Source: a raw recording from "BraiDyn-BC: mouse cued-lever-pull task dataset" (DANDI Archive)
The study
A data collection in which 25 water-restricted, head-fixed mice learned over 15 sessions to pull a lever with the right forelimb within 1 s of a tone and hold it for water, during wide-field cortical imaging. Rest and sensory-stimulation recordings were also made.

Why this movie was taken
One session of many, not chosen for its content: female VG1-GC#122 (VGluT1-Cre::Ai162, 167 days), awake, training day 9 (31 of 66 trials rewarded). GCaMP6s in excitatory neurons reports population calcium through the intact skull, not single cells. Olfactory bulbs top, visual cortex bottom, left hemisphere left. Left panel: blue-excited fluorescence, fixed contrast. Right: blue minus violet dF/F against each pixel's 25th percentile in the clip, -7.0% (black) to +35.1% (white); some blood-flow signal may remain on vessels. Clip 0 to 59.4 s, 199 frames about 0.3 s apart, each averaging 9 raw frames, so faster changes are blurred; spatial scale not recorded. Tones (0.2 s): 3.9 s (successful pull, water at 4.5 s) and 16.5 s (missed, no water). Lever pulls: 4.5, 5.5-10.0, 11.5-12.9 s (intermittent), then short pulls every few seconds from 19.8 to 56.5 s. Licks: 0-3.3, 5.5-13.6, 16.1-16.9 s, then mostly around the later pulls.

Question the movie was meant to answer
How does activity across dorsal cortex relate to the tones, water, movement and licking, if at all?

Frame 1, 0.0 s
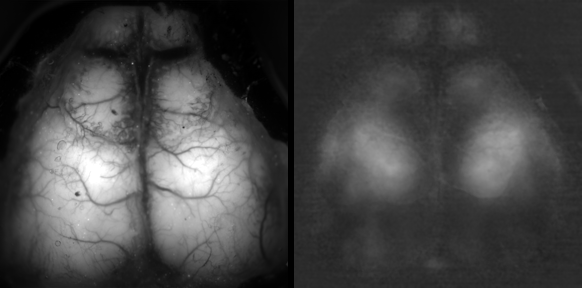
The dorsal cortex of an awake, head-fixed mouse is being filmed through the skull, with GCaMP6s in the VGluT1 excitatory neurons reporting their pooled calcium. Somatosensory and motor areas in the middle and front of each hemisphere exchange signals through dense cortical and thalamic loops, callosal axons couple the two sides, and visual and retrosplenial cortex lie behind and along the midline. When neurons fire, calcium enters and the indicator brightens, then decays over roughly a second, so each area's signal trails its spiking. The session tests how these areas respond to a tone, a right-forelimb pull, water and licking, which overlap in time and will be hard to separate.

Before any tone or pull, the cortex is already active while the mouse licks. Both hemispheres carry a large, nearly mirror-image patch, probably limb and trunk somatosensory cortex, at roughly 15-20% above baseline. Weaker activity extends laterally, perhaps into face or whisker cortex, and into frontal motor cortex and the olfactory bulbs; midline and most posterior cortex stay near baseline. This symmetry fits body movement or arousal accompanying licking better than a one-sided forelimb command, but one frame cannot show what drives it. Resting fluorescence also differs between regions, reflecting expression and overlying vessels as well as activity.

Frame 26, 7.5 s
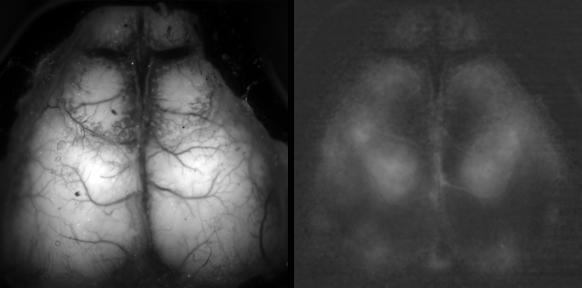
Around the rewarded pull, the excitatory neurons shift from activity centred on the paired somatosensory patches toward a brief, wider sensorimotor pattern. The patches halve by 1.2 s and recover by 3.0 s, the right more fully, all within one licking bout. Licking alone therefore does not set their strength, which weakens my earlier link; posture, limb movement or arousal remain possible, since recorded body movement stays well above the session average. The 3.9 s tone brings no visible rise.

At 4.8-5.1 s, around the pull and water, calcium is high on both sides and reaches further forward and laterally, probably into forelimb and face areas. It is only slightly stronger in the left hemisphere, opposite the working limb, so pull, tone and reward cannot be separated. At 5.7-6.0 s, as pulling and licking resume, the whole sensorimotor field peaks, with an arc of frontal and lateral cortex about 6-7% above baseline and paired posterior spots, probably in visual cortex. Arc and patches sink together by 6.9 s although pulling and licking continue, then partly return by 7.5 s. Anterolateral motor cortex is known to help control licking, but its activity does not last through the bout, so drinking onset, pull onset or arousal may contribute. The midline signal follows the sinus and a joining vein, suggesting residual blood signal.

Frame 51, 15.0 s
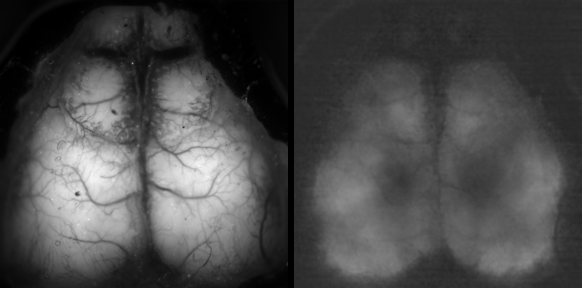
The cortex moves from sustained, limb-centred sensorimotor activity into a broad pattern that nearly inverts it, once pulling and licking have ended. Through 13.8 s the paired somatosensory patches stay active at varying strength, while the frontal arc has largely faded by 8.7-9.9 s although licking and pulling continue. That argues against either action alone sustaining the arc; early drinking or arousal remain possible. For most of this period the left patch is slightly the stronger, opposite the working limb, but near the 11.5 s pull the right one briefly leads, so posture or other limbs probably contribute.

By 15.0 s, with no new tone, these patches have fallen close to baseline and the olfactory bulb signal has faded, while medial frontal, lateral and posterior cortex, including probable visual areas, rise on both sides. Body movement has dropped to about a fifth of the session average, so the loss of limb-area calcium fits reduced movement feedback. In other mice, quiet wakefulness often brings slow, widespread, bilateral activity, which this may be; a movement-offset response, anticipation or residual blood signal could also contribute.

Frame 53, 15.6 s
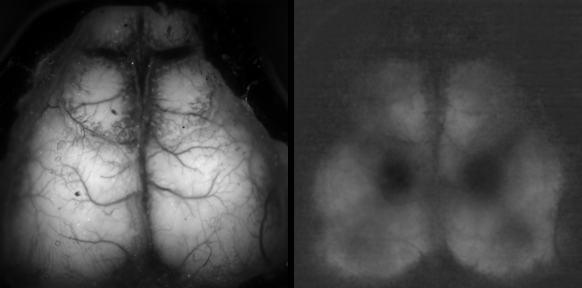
The excitatory neurons produce a brief burst shared across most of dorsal cortex, while the limb areas stay out of it. By 15.3 s calcium climbs together in medial frontal, lateral and posterior cortex of both hemispheres, then falls back by 15.6 s to about its earlier level or lower. The somatosensory patches barely rise with the burst, then drop slightly below baseline, with a sharp outline that probably follows a limb area border.

No tone, pull or lick occurs here, so the burst is probably internally generated, perhaps a slow wave of quiet wakefulness shared through callosal and thalamocortical loops; unrecorded whisker or posture changes remain possible. Reduced limb feedback, perhaps with local inhibition, could silence the patches. A uniform lighting change would not spare them, but the fall is fast for GCaMP6s, so some residual optical or blood signal cannot be excluded. Paired dimmer spots, clearer on the right, also emerge in probable visual cortex, so posterior areas do not act as one unit.

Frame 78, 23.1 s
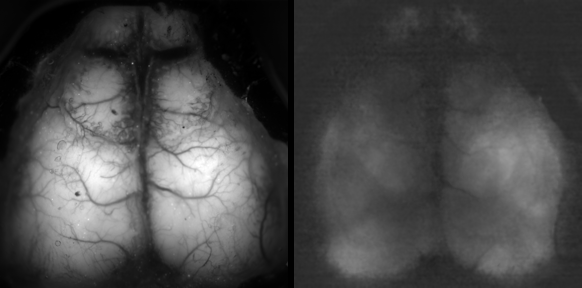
The excitatory neurons switch between limb-area activity and its near inverse as the mouse passes from licking to stillness and then to unrewarded pulling. At 16.8 s, just after the missed tone, the silent somatosensory patches are active again, more on the right, and both olfactory bulbs brighten by 17.1 s. Licking began at 16.1 s, and limb calcium was already rising by the sample containing the 16.5 s tone, so movement or arousal could explain this as well as sound; sniffing could drive the bulbs.

By 18.0 s most of cortex falls to or below baseline, except one spot in right posterior, probably visual, cortex. By 19.2 s both visual areas and midline cortex are active while limb areas drop well below baseline. This return of the earlier pattern, without recorded licks or pulls and with body movement about a third of average, supports a link to stillness, though preparation for the 19.8 s pull is possible.

At that pull, sensorimotor cortex rises on both sides from 20.1 s, more on the left, opposite the working limb. That fits forelimb command or feedback. After a near-baseline lull at 21.9 s, a second pull at 22.2-22.5 s brings a weaker, even rise; the right side leads only from 22.8 s, after that pull, and dominates at 23.1 s. Body movement is then about twice average, so posture or other limbs may drive it.

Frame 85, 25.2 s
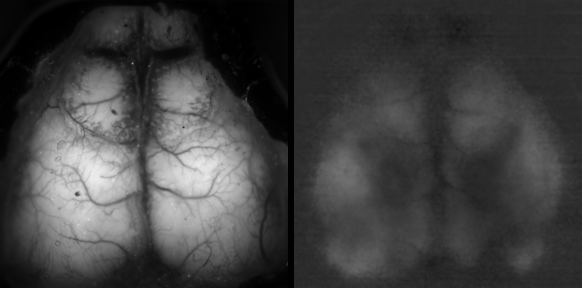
The excitatory neurons again pass from limb-area activity through a broad lull into its near inverse, but visual cortex follows its own course. While the right sensorimotor bias persists to 24.0 s, calcium builds in both posterolateral, probably visual, areas. These stay active at 24.6 s as sensorimotor cortex collapses on both sides, so the two systems are not simply sharing one arousal signal. Visual input or eye movement could drive the posterior areas, but neither is reported here.

By 24.9 s most of cortex lies below baseline, except these areas and a left lateral patch, probably whisker cortex. At 25.2 s medial frontal and lateral cortex rise bilaterally while limb areas remain low and the visual signal wanes. A similar sequence ran from 18.0 to 19.2 s, suggesting a recurring network state, perhaps a pause between movements. The rapid fall, with sinus and veins darkening, may include residual blood signal.

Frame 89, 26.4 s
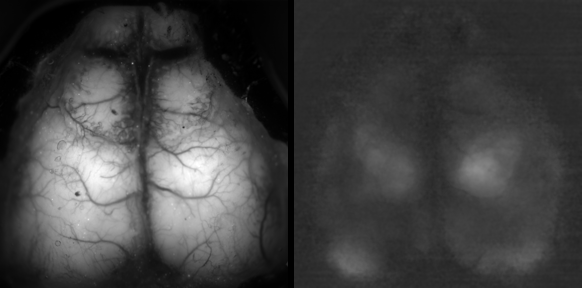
The excitatory neurons fire a cortex-wide burst as the mouse pulls and licks, and activity then lingers in limb areas. At 25.5 s, within the sampling step in which an unrewarded pull and a lick bout begin (both 25.6 s), calcium jumps in both hemispheres, reaching 26-30% above baseline in frontal, lateral and left posterior, probably visual, cortex. The frontal-lateral rise at 25.2 s preceded the recorded pull and now looks more like the burst's leading edge than a settled pause, fitting motor preparation or arousal.

Limb areas join strongly too, at about 16-21%, unlike at 15.3 s, when the mouse was nearly still. As the rest fades from 25.8 s, paired patches, probably hindlimb and trunk cortex, stand out. The left one simply fades more slowly, while the right holds near 20% until 26.1 s, with weaker forward and lateral extensions, perhaps forelimb cortex, by 26.4 s. This order fits preparation, movement and then body feedback, though it does not prove that sequence. The right bias again argues against a simple right-forelimb command. Visual cortex stays active, first mainly on the left. The bulbs stay quiet and part of right visual cortex lags, so one shared optical change cannot explain the burst; residual blood signal may still sharpen its fall.

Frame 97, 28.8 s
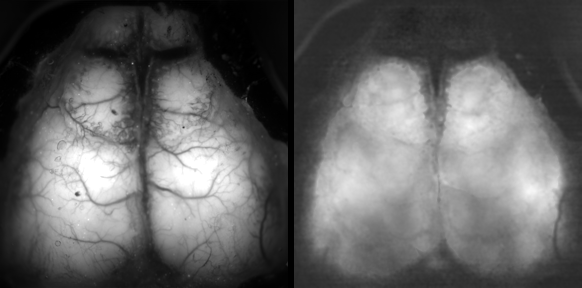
The excitatory neurons in frontal, limb and lateral cortex fall quiet together, then fire in a second cortex-wide burst with the next pull. The limb patches fade by 26.7 s, left before right, and by 27.3 s most of sensorimotor cortex is far below baseline on both sides, while visual and posterior midline cortex stay active. The trough lasts past 27.9 s, lifting first in front, so it outlasts a momentary optical flicker; reduced firing, shared inhibition or residual blood signal could contribute.

At 28.5 s, as an unrewarded pull starts (28.6-29.3 s), frontal and lateral areas rise on both sides with limb areas lagging, and by 28.8 s, when licks begin, nearly all of dorsal cortex is high, limb areas included. The olfactory bulbs barely join. This repeats the 25.2-25.5 s order and its match to a pull, so motor command, arousal and feedback probably contribute. No tone occurs. Abnormal synchrony cannot be excluded: large events, mostly anterolateral and bilateral, recur at about 0.1-0.5 Hz in some GCaMP6 lines, rarely with this Cre driver and untested in that study with this reporter (PMC5604087). This sampling is too slow to recognise them.

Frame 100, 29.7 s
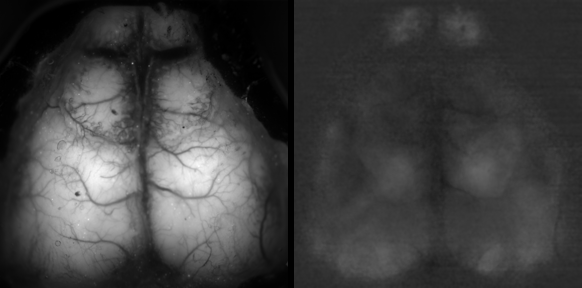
The excitatory neurons end the cortex-wide burst within about a second, as the pull and licks finish (29.3 and 29.1 s), and the olfactory bulbs become active as the cortex quiets. Frontal cortex falls fastest, about half as bright by 29.1 s and near baseline by 29.7 s, so firing probably stopped abruptly and together; the fall is fast for GCaMP6s, and dark midline and vein tracks suggest some residual blood signal.

The paired limb patches stand out by 29.4 s, right slightly stronger, as after the 25.5 s burst. Here both only decline more slowly than their surroundings, so limb neurons may keep firing a little longer, perhaps with body feedback from the pull, rather than starting anew. Weak posterior, probably visual, activity also remains on both sides.

Both bulbs brighten, faintly by 29.4 s and clearly by 29.7 s, after barely joining the burst. Mitral and tufted cells express VGluT1, so sniffing or odour input could drive this, though breathing was not reported. Opposite changes in bulb and cortex argue against one shared optical artefact.

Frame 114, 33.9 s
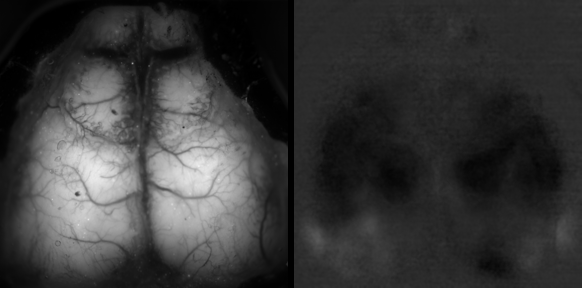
The excitatory neurons run through another trough and burst, but this time the burst is concentrated in frontal and lateral cortex. At 30.3 s sensorimotor cortex is far below baseline on both sides, while visual areas, mainly right, and the bulbs remain active. Medial frontal, probably motor, and lateral cortex, probably whisker or face areas, begin to rise at 30.9 s and are strongly active at 31.2 s, most in left lateral cortex, in the sampling step in which a short pull and licks begin (both 31.3 s). These areas are known to be reciprocally connected, so licking, whisking or the pull could engage them together; whisking was not reported.

The probable forelimb fringe joins moderately, more on the right, but the medial limb centres stay near baseline, then drop clearly below it by 32.4-33.3 s as the burst fades. A pull can therefore come without strong limb-centre activity, which weakens my movement-then-feedback sequence. Body movement at 32-34 s is about a tenth of average, which suits the deep limb trough. The bulbs fall before the burst. Visual cortex dips at 32.4 s, rebounds mostly on the right at 33.3 s, and wanes by 33.9 s as the trough eases. No tone occurs; arousal, abnormal synchrony or residual blood signal could still contribute.

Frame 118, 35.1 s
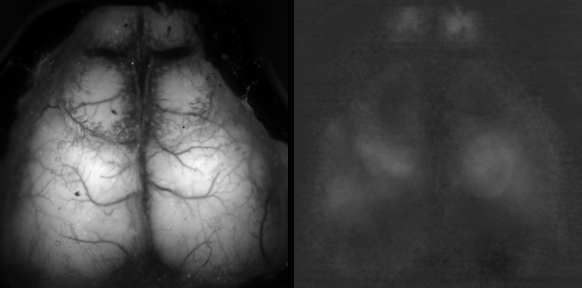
The excitatory neurons break out of the trough into another strong cortex-wide burst with a pull, then quiet in a familiar order. Between 33.9 and 34.2 s, at the start of an unrewarded pull (34.1-34.9 s), calcium jumps almost together in both hemispheres, highest in frontal motor and left lateral, probably whisker, cortex. Limb areas join from well below baseline to about 20%, so the preceding silence did not prevent their recruitment. No frontal-lateral lead is resolved this time. Paired posterior spots, probably in visual cortex, stay low, so the burst does not recruit every area. Licks come only at 34.4-34.6 s, after the peak, so licking itself does not start this burst.

Frontal cortex fades fastest, leaving the limb patches prominent by 34.8 s and the right one larger at 35.1 s, with a weak left lateral remnant. The bulbs brighten again as cortex quiets, right first, repeating 29.1-29.7 s. This supports a linked sequence, perhaps movement or arousal followed by body feedback and sniffing, though breathing was not reported. No tone occurs. Abnormal synchrony remains possible.

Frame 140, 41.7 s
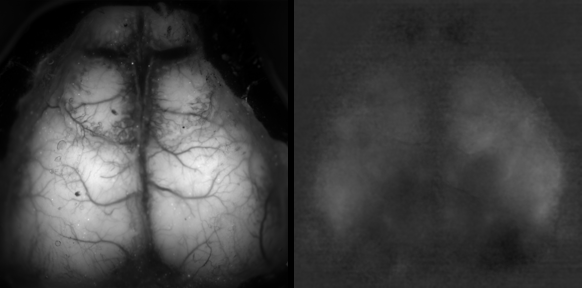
The excitatory neurons pass from a deep trough through the frontal-lateral state into about three seconds of limb-area activity during repeated pulls, then return to a frontal-lateral pattern. At 36.3 s sensorimotor cortex is far below baseline on both sides while probable visual cortex, mainly right, is active, the same pairing as in earlier troughs. By 37.2 s medial frontal, lateral and posterior midline cortex rise around quiet limb areas. Frontal calcium starts up at 36.6 s, almost a second before the 37.5 s pull, fitting motor preparation or arousal.

During and just after that pull (37.5-38.2 s), with licking, both limb patches become active, left slightly more, with an anterolateral arc at 38.4 s like that around 6 s. This pull brings no sharp cortex-wide burst. The patches dip near 39.3 s, recover with the next pull (39.4-39.7 s), and last past another at 40.5 s, after the arc and licking have stopped. Limb movement or its feedback fits this better than licking does. The sinus and a joining vein brighten at 39.6 s, probably residual blood signal.

At 41.7 s the limb patches are quiet and frontal-lateral activity returns, stronger on the right. The bulbs are active from 38.4 to 40.5 s but below baseline at 37.2 and 41.7 s, so they may follow a behavioural state, perhaps through sniffing, rather than only the end of a burst.

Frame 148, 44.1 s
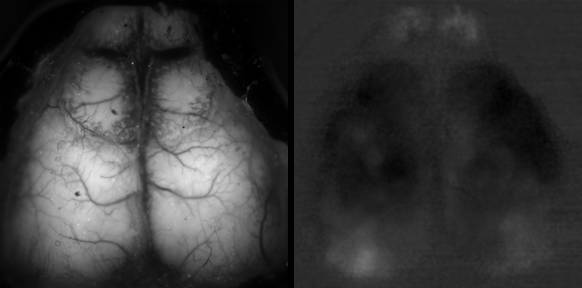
The excitatory neurons fire another strong burst at the onset of a pull, and limb areas then outlast the rest before sensorimotor cortex falls silent. At 42.0 s, within the sampling step in which an unrewarded pull (42.1-42.8 s) and licks begin, calcium jumps in frontal motor and lateral, probably whisker, cortex on both sides, so the frontal-lateral pattern at 41.7 s now looks like the burst's leading edge. Probable forelimb cortex joins nearly as strongly, the medial limb centres about half as much, and probable visual cortex stays low.

As frontal and lateral activity drops by 42.6 s, the limb patches stand out and persist to 43.2 s, the right one larger. They hold near 10-12% while their surroundings fall, so this is prolonged firing, as on the right after 25.5 s, rather than new recruitment. Body feedback from the pull could sustain it.

The bulbs switch on at 42.9 s, just after the pull, while limb areas are still active, and outlast them, fitting sniffing or arousal late in the sequence. By 44.1 s the trough returns with visual activity, this time mainly left. Bright sinus and vessel edges at 42.0 s suggest residual blood signal in the peak; abnormal synchrony remains possible.

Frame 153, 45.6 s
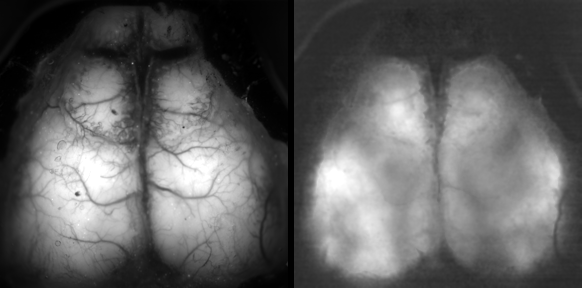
The excitatory neurons build slowly from the trough, then fire abruptly together in another cortex-wide burst as a pull begins. At 44.4-44.7 s sensorimotor cortex is silent while probable visual areas are active on both sides, left stronger. By 45.0 s calcium rises in medial frontal and posterior midline, probably retrosplenial, cortex, more on the right, and by 45.3 s in left lateral, probably whisker, cortex. The limb areas stay quiet, most deeply as a compact left patch, with an oblique right band that is recovering, suggesting local inhibition or lost drive.

Between 45.3 and 45.6 s nearly all of dorsal cortex jumps, most in left lateral, frontal and posterior cortex, with limb areas recruited more weakly. An unrewarded pull starts at 45.6 s and licks at 45.7 s, so the slow build-up precedes both by about half a second and the sudden spread coincides with the movement. Motor preparation or arousal ending in a command would fit; recurrent excitation crossing a threshold, or abnormal synchrony, could give the abruptness. Left visual cortex joins strongly, so its low signal at 34.2 and 42.0 s was not a fixed exclusion. The bulbs fell by 44.4 s and stay quiet, again separating them from burst onset.

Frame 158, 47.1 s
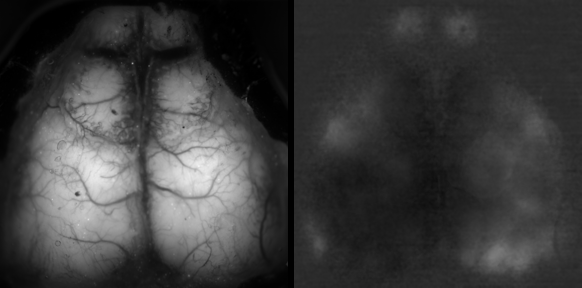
The excitatory neurons end this burst with the familiar handover to limb areas, then fall into another trough. By 45.9 s frontal and left lateral activity is dropping while the right limb patch, quieter than its surroundings at the peak, brightens slightly; it stands out by 46.2 s and persists to 46.8 s, after the pull and licks end (46.1 and 46.0 s). That is modest delayed recruitment on the right, whereas the left patch mostly declines more slowly than its neighbours. Body feedback after the pull fits, but the working right forelimb does not explain the repeated right bias.

The bulbs appear faintly by 46.2 s and strengthen as cortex quiets, consistent with sniffing late in the sequence. By 47.1 s medial and limb cortex is near or below baseline, leaving weak anterolateral spots, probably face or forelimb areas. Right visual cortex, recruited less than the left by the burst, is now active, while most of the strongly recruited left is silent. Adaptation or inhibition after strong firing could cause this swap, though visual input remains possible. Dark midline tissue suggests some residual blood signal.

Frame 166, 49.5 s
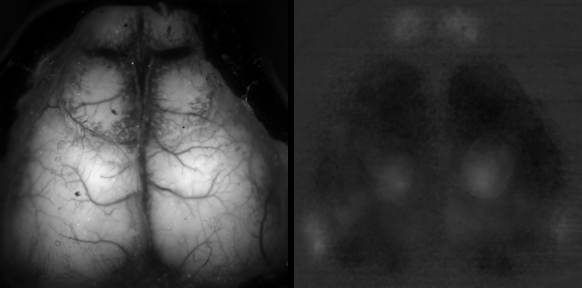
The excitatory neurons cycle again from trough to burst around a pull, with limb centres and visual areas largely left out, then leave compact limb patches behind. By 48.0 s calcium rises in frontal motor and left lateral, probably whisker, cortex, before the pull recorded at 48.4-48.8 s. By 48.3 s both are very strong, with the left hemisphere leading in amplitude, as is probable forelimb cortex. The round medial limb patches and paired posterior, probably visual, spots stay low on both sides, so a burst can spread around them, perhaps because of local inhibition or weak input. Both visual spots are low even though the left was recruited more by the last burst, so my suggestion of adaptation after firing does not explain this.

The right limb patch rises only slightly, to about 8% at 48.9 s, as the rest fades, and stands out by 49.2 s. The left becomes visible by 49.5 s mainly because frontal and lateral cortex sinks below baseline around it. Delayed recruitment is thus weak and one-sided; body feedback fits but is not proven. The bulbs, only faint during the burst, are active again by 48.9-49.2 s.

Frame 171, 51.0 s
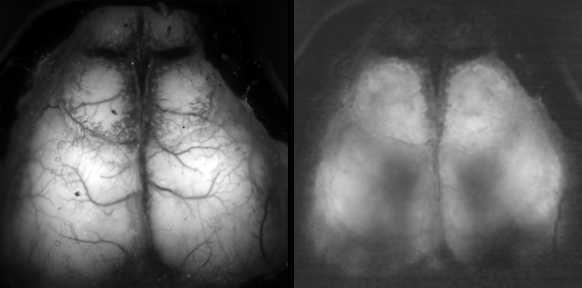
The excitatory neurons begin the next burst from the posterior and midline cortex while the previous limb activity is still fading. At 49.8 s the compact limb patches persist weakly as frontal and lateral cortex sinks deeper below baseline, so limb areas can stay active inside the trough. The right patch fades by 50.1 s, before the left. Meanwhile visual, mainly left, and probable retrosplenial cortex rise through 50.4 s, before frontal and lateral areas. The frontal-lateral pattern is thus not always the earliest leading edge, as the midline start at 45.0 s already hinted.

By 50.7 s frontal motor and lateral, probably whisker, cortex climb on both sides, and by 51.0 s, as a pull (51.0-51.3 s) and licks begin, they are strongly active. The limb areas remain comparatively quiet, and the visual spots dim as the burst peaks, so early activity there does not ensure recruitment. The bulbs switch off as the burst builds. The peaks at 45.6, 48.3 and 51.0 s each fall within one sampling step of a pull, so their roughly 3 s spacing follows the mouse's own pulling. The rise starts before the pull, so the cycle may prepare the movement, or arousal may drive both.

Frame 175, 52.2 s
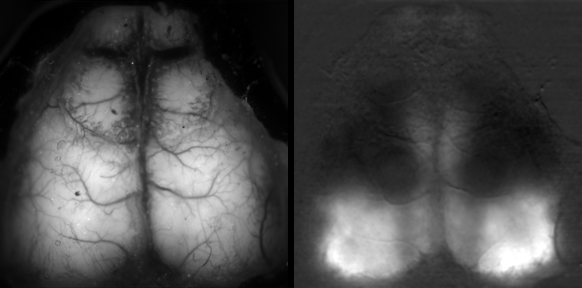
The excitatory neurons finish the burst with brief lingering limb-area activity, then visual cortex fires an abrupt burst of its own. Frontal and lateral activity collapses by 51.3-51.6 s, as the pull and licks end, and the limb patches, low at the peak, stand out weakly on both sides, the right broader. By 51.9 s the cortex is near baseline and the bulbs are active, repeating the earlier order.

At 52.2 s, within one sampling step, probable primary and higher visual areas rise in both hemispheres to about 30%, reaching the top of the display range in places, while limb and forelimb areas dip modestly below baseline and the bulbs fade. Midline, probably retrosplenial, cortex joins more weakly, at about 13%. Earlier trough activity here was patchier and weaker, so this looks like synchronous recruitment of a whole visual network. No pull, lick or tone occurs, so it is not tied to the task actions. A light change, an eye movement or blink, or internally generated, possibly abnormal, synchrony could cause it; none is reported. Embossed vessel edges suggest slight tissue movement, but that alone would not produce such broad, area-shaped activity.

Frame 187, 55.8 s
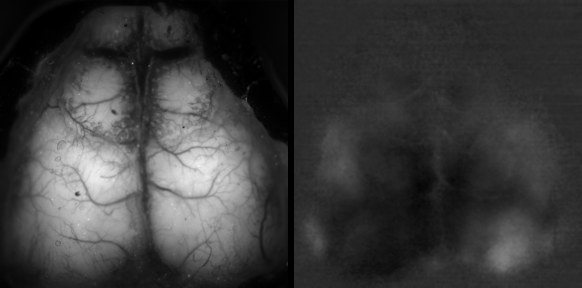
The excitatory neurons let the visual burst fade through medial cortex, then return to the sensorimotor sequence. By 52.8 s visual calcium has dropped steeply while retrosplenial cortex stays active and a medial frontal wedge strengthens, fitting known visual-retrosplenial-frontal connections. Dim spots open within both visual areas and go below baseline by 53.4 s, so these strongly driven sites quiet faster than medial neighbours, perhaps through inhibition. Limb areas meanwhile reach a deep trough, while body movement is about a fifth of average.

By 54.0 s, with a pull and licks that begin at 53.8 s, frontal, lateral and limb cortex rise on both sides, to only about 4-8%, so a pull can come without a strong burst. Limb patches dominate at 54.6-55.2 s, the right persisting longer, as the bulbs come on and frontal cortex falls: the familiar order, with body movement now high. The visual event did not visibly delay the next pull, which came about 3 s after the last. At 55.8 s medial and limb cortex is quiet and right visual cortex is active near its earlier dim spot, so that suppression was temporary. Bright sinus and vein tracks suggest residual blood signal.

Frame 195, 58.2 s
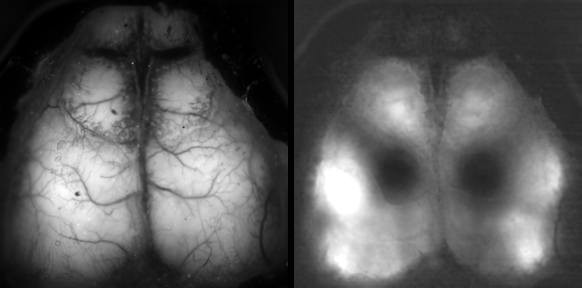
The excitatory neurons fire two bursts about 2 s apart that recruit different networks, one with a pull and one without. At 56.1 s, within one sampling step of a pull and licks (from 56.2-56.3 s), calcium jumps in frontal motor and lateral cortex on both sides, with strong limb-area activity, about 16-27% and higher on the right. Left visual cortex stays silent and the right rises only slightly. The burst fades by 56.7-57.0 s, leaving the right limb patch faintly outlined as the bulbs come on: the usual order.

By 57.9 s sensorimotor cortex is deeply quiet while visual and retrosplenial cortex rise. At 58.2 s both visual areas join a second burst, strongest in left lateral, probably whisker, cortex. The round limb areas only return to about baseline, perhaps held down by local inhibition or lacking input.

The last recorded pull ended at 56.5 s and the last lick at 56.4 s, and no tone occurs, so this second burst needs none of them at its onset, like the one at 15.3 s. Internal generation, including abnormal synchrony, gains support, though arousal or unrecorded face movement remain possible. Both pull-free bursts spared the limb centres, whereas the pull at 56.2 s came with strong limb calcium.

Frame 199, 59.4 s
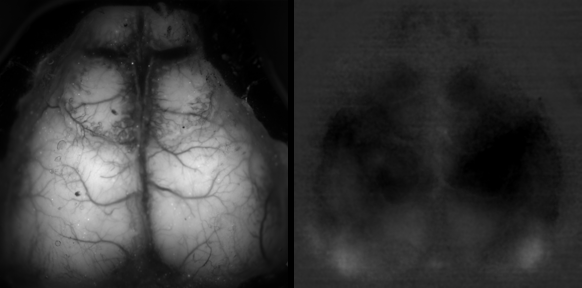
The excitatory neurons end this burst without the usual handover to limb areas or the bulbs. Calcium falls together on both sides from 58.5 s. Frontal cortex is weak by 58.8 s and below baseline by 59.1 s, while lateral, probably whisker, cortex fades a little later. Limb areas never rise more than slightly above baseline and sink further, with the right trough deepest and broadest, on the side that usually led the handover. The posterolateral, probably visual, spots alone stay active to the end, so the trough spares them again.

No pull or lick is recorded after 56.5 s and body movement is below average. After the other pull-free burst, at 15.3 s, limb areas also stayed quiet until licking began. Both cases fit body movement or its feedback driving the limb areas, and perhaps sniffing driving the bulbs, but two cases cannot prove it, and the limb centres were weak at the 31.3 s pull too. Reduced drive or inhibition after the burst could deepen the trough, as could uncorrected blood signal.

Across the clip, limb activity rises and falls with body movement, and most strong bursts accompany pulls; since licks come with them, and there are only two tones and one reward, their separate effects cannot be told apart.

